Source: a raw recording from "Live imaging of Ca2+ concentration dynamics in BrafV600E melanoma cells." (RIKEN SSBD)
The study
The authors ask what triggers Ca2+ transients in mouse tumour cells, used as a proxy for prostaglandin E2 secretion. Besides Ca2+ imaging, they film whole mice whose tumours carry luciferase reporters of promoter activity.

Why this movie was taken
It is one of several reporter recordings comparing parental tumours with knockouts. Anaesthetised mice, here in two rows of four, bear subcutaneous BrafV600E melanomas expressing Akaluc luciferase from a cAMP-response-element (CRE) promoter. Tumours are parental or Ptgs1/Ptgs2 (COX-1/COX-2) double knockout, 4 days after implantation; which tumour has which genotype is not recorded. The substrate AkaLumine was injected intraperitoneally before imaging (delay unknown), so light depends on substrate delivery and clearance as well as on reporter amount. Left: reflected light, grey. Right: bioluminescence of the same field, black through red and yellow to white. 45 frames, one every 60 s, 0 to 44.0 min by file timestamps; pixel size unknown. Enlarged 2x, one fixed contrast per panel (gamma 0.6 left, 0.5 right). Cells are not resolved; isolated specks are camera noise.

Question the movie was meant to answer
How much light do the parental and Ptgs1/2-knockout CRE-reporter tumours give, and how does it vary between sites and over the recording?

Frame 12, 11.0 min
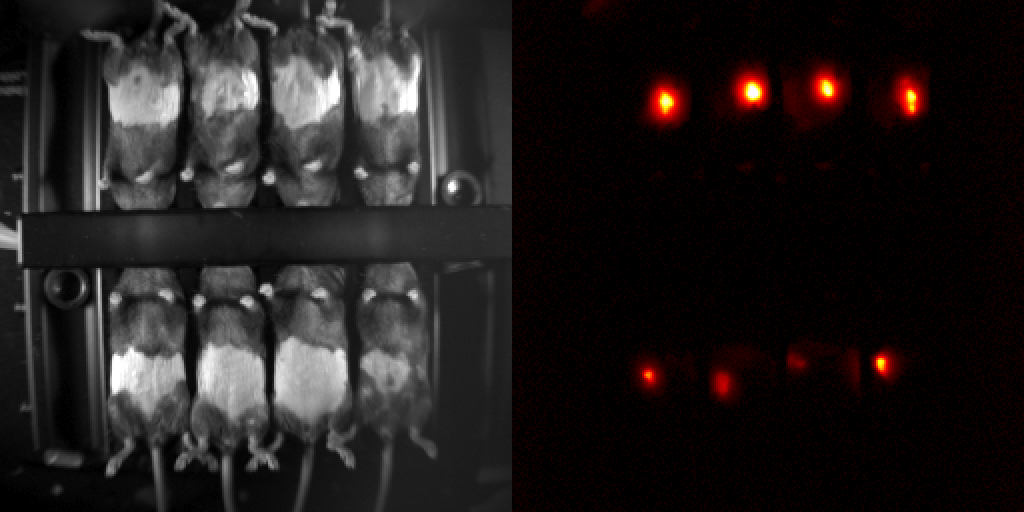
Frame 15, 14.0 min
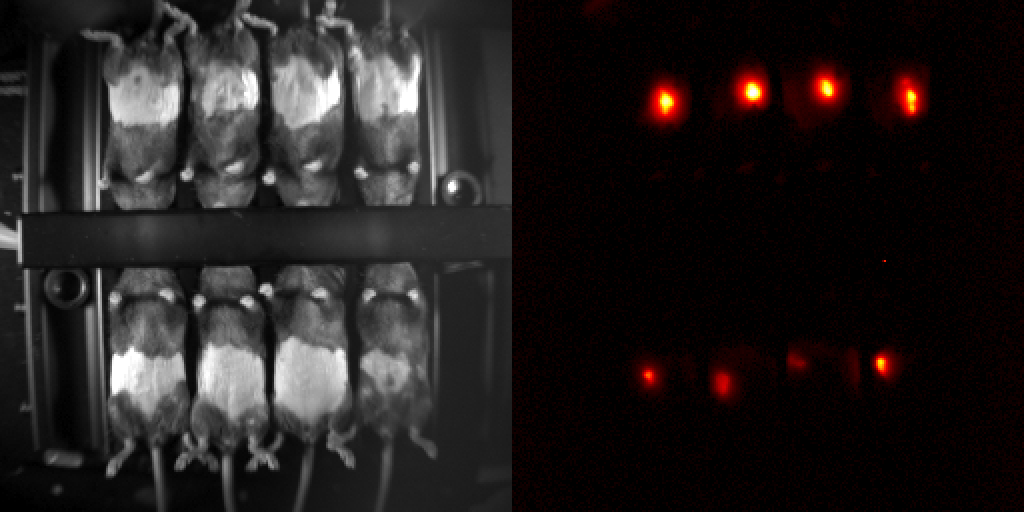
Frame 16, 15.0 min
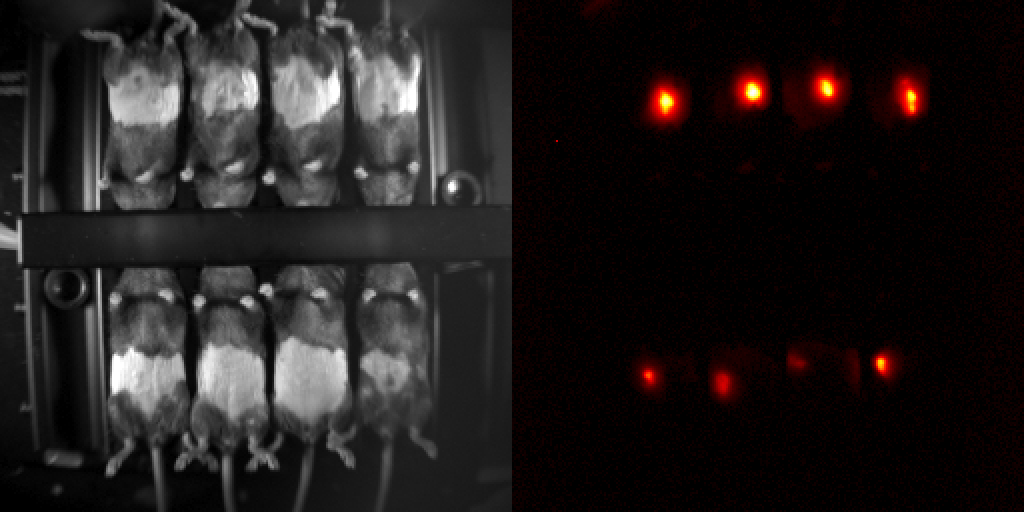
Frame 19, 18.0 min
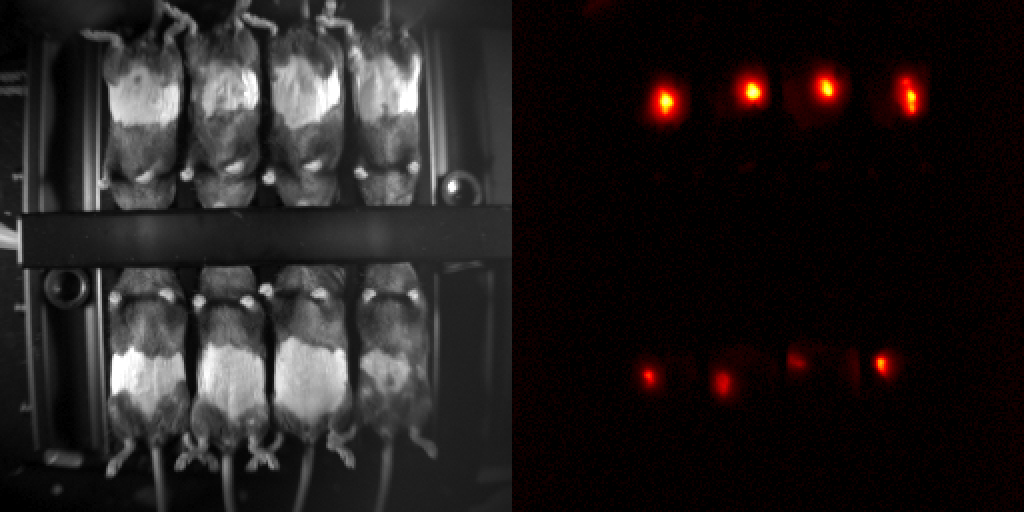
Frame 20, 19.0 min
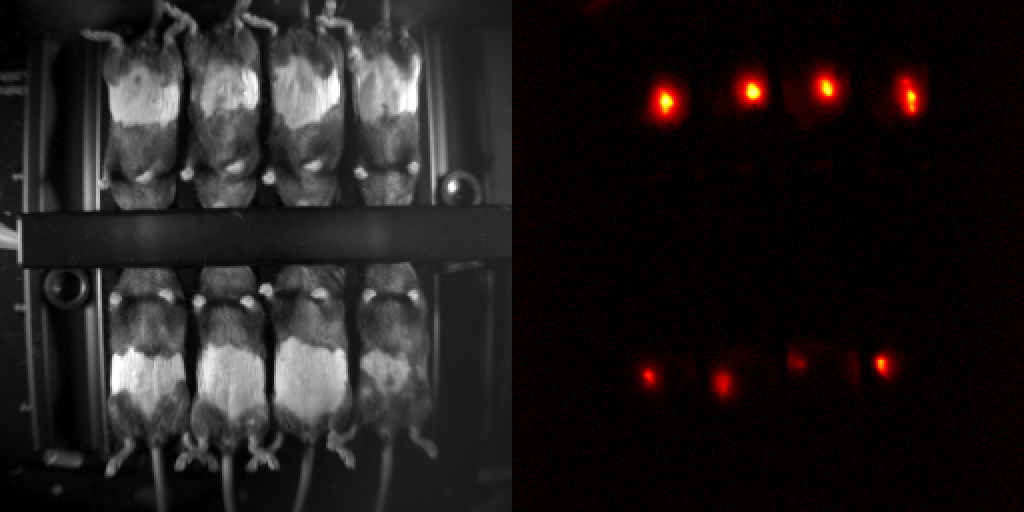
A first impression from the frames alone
One tumour contains regions with opposite light courses: a tail-side peak emerges while the older peaks fade. Seen: two adjoining peaks are present from the start. A third separates toward the tail at about 11 min, strengthens until about 24 min, then holds while the older peaks fade, so the regions are nearly equal by 44 min. The mouse shows no lasting shift. Injection time and peritoneal uptake are shared within one animal, so they cannot explain the difference. Inference: local perfusion, diffusion distance, depletion of substrate by cells or a separate implant deposit probably sets when AkaLumine arrives. A whole-tumour total would hide this. A slow posture change at the body edge remains possible.

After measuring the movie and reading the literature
One tumour patch lights up late, in surges
In one mouse, a small patch at the tail end of the glowing tumour brightens from almost nothing, in a few surges about five minutes apart, while the rest fades; uneven local supply of substrate or oxygen is the likeliest reason, but supply was not measured.

What cannot be tested comes first: nobody measured blood flow, oxygen or substrate arrival, and the source paper was not found. The cause is therefore inference.

What is seen is solid, in one tumour. In the fourth upper mouse a tail-side spot climbs 8.5-fold in 44 minutes while the two older peaks crest at frame 9 and fall to 26-31%. Nothing there is clipped. Unmixing gives the spot under 1% of the tumour's light at first and about half at the end, so a whole-tumour total hides it. Under one fixed rule this occurs in 1 of 7 testable sites here, 0 of 8 in the Gnaq movie, and in Figure5D only in a diffusely glowing abdomen. It is thus an isolated case, not a property of these tumours.

The first reader missed that the rise is uneven. The spot surges at frames 19, 24 and 29, with troughs at 17, 21 and 27, then steadies. The swings are at least seven times the noise at equal brightness, and surge and slow-rise maps share a centre within 0.3 pixel: one fixed source changes brightness, and its neighbours do not take part. A five-frame rhythm beats autoregressive noise (p about 0.002), but it is three cycles chosen after the fact and sampled once a minute, so the period could be aliased.

Evidence against a supply explanation deserves equal space. A slow posture component tracks the slow rise (r = 0.86). The lamp cycles at the same period, though the match is no better than chance shifts and other sites do not follow it. The grey image is a snapshot and can miss brief movement. Against posture, the skin at the spot moves under 0.1 pixel, gasps leave it unchanged, another mouse drifts more without a new peak, and reflectance there hardly varies.

The likeliest account is a separate lobe or deposit that AkaLumine or oxygen reaches late and unevenly. The nearest known paper, PMC2910476, reports late whole-tumour peaks in young implants and blames immature vessels. Oxygen loss dims luciferase reversibly (PMC3723249), and tumour flow fluctuates spontaneously, though with 9-14 minute periods (PMC3356280). Falls of 0.23-0.24 ln units per minute, nearly three times the fastest of the main peak, argue against diffusion alone. Left as new: opposite courses inside one site, and the surges, in one animal. Genotype is unknown, so nothing follows about COX. The deciding experiment is the same imaging with laser-speckle flow or oximetry over the spot, video of posture, and sections for vessels and hypoxia.

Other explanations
1) Slow posture change or a fur/skin fold uncovering the spot: about 20% for the rise, 30% for the surges. For: a grey-image component drifts with ln A (r = 0.86); A lies just below a dark fur edge; grey is a snapshot and not simultaneous with the light exposure, so brief motion can be missed. Against: patch skin moves <0.1 px; the first upper mouse drifts 0.41 px without a new peak; gasps at frames 33 and 37 leave A unchanged; lamp-corrected reflectance at A falls 3.2% and varies 0.23% in frames 12-32; the surge map shows no displacement dipole. 2) Lamp or camera modulation of the light channel: about 5%. For: the lamp cycles at about 5 frames and maxima coincide at 19, 24, 29; lagged correlation reaches 0.50. Against: the other sites do not surge with it (lamp correlations 0.08-0.17); zero-lag match 0.25-0.27 is exceeded by 38% of circular shifts. 3) Aliasing of a faster rhythm sampled once a minute: the fluctuation would be real but its 5-min period false; not testable here. 4) Scatter from B: falls with B (<1%). 5) Static diffusion or substrate depletion alone: can give the rise, not the dips (about 15%, within late supply). 6) CRE induction in A: cannot give 20%/min falls (about 3%). 7) Changing blood absorption above A: about 5%; lamp wavelength unknown.

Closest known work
Nearest: PMC2910476 (opened in passages): bioluminescence of subcutaneous mouse tumours peaks later soon after inoculation, attributed by its authors to immature vasculature. Same: supply-limited kinetics in young implants. Differs: whole-tumour ROI, D-luciferin, injected subcutaneously. What is left as new: opposite courses within one glowing site, and surges in one patch. PMC3356280 (opened): spontaneous tumour flow fluctuations in mice, median periods about 9-14 min; slower, no luciferase. PMC3723249 (opened): hypoxia and hypoperfusion reversibly dim luciferase; no spontaneous cycles in the passages read. PMC3427339 and PMC3460997 (opened): dynamic bioluminescence as a perfusion readout after drugs; no surging subregion in the passages read. PMC10945702 (opened): related biology only.

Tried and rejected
Measurements against my reading: fixed-rule repeat 0 of 8 in GqKO and none in a discrete Figure5D tumour; slow grey component r = 0.86 with ln A; surge period equals the lamp's; a grey component correlates 0.33 with the surges and the patch's y shift 0.38 and the left leg's 0.42, both from shifts of a few hundredths of a pixel; other dim sites are jittery too (lower first mouse here SD 0.103, GqKO lower third 0.108), though their cores jitter with them. Tested and not supportive of artefact: duplicate frames, clipping, scatter, gasps, skin reflectance, noise-matched halos. Uninformative: surge-versus-trough grey contrast, contaminated by lamp shading; high-pass correlations near 0.5 of all sites with A are dominated by the shared early rise, and in frames 15-36 are -0.29 to 0.32. Processing: the surges are visible in single unaveraged frames; display gamma and 8-bit depth cannot make one patch rise while its neighbour falls; smoothing, averaging and NMF were used only to quantify. The image is a projection, so separate depths or deposits may overlap; exposure time and sampling phase are unknown.

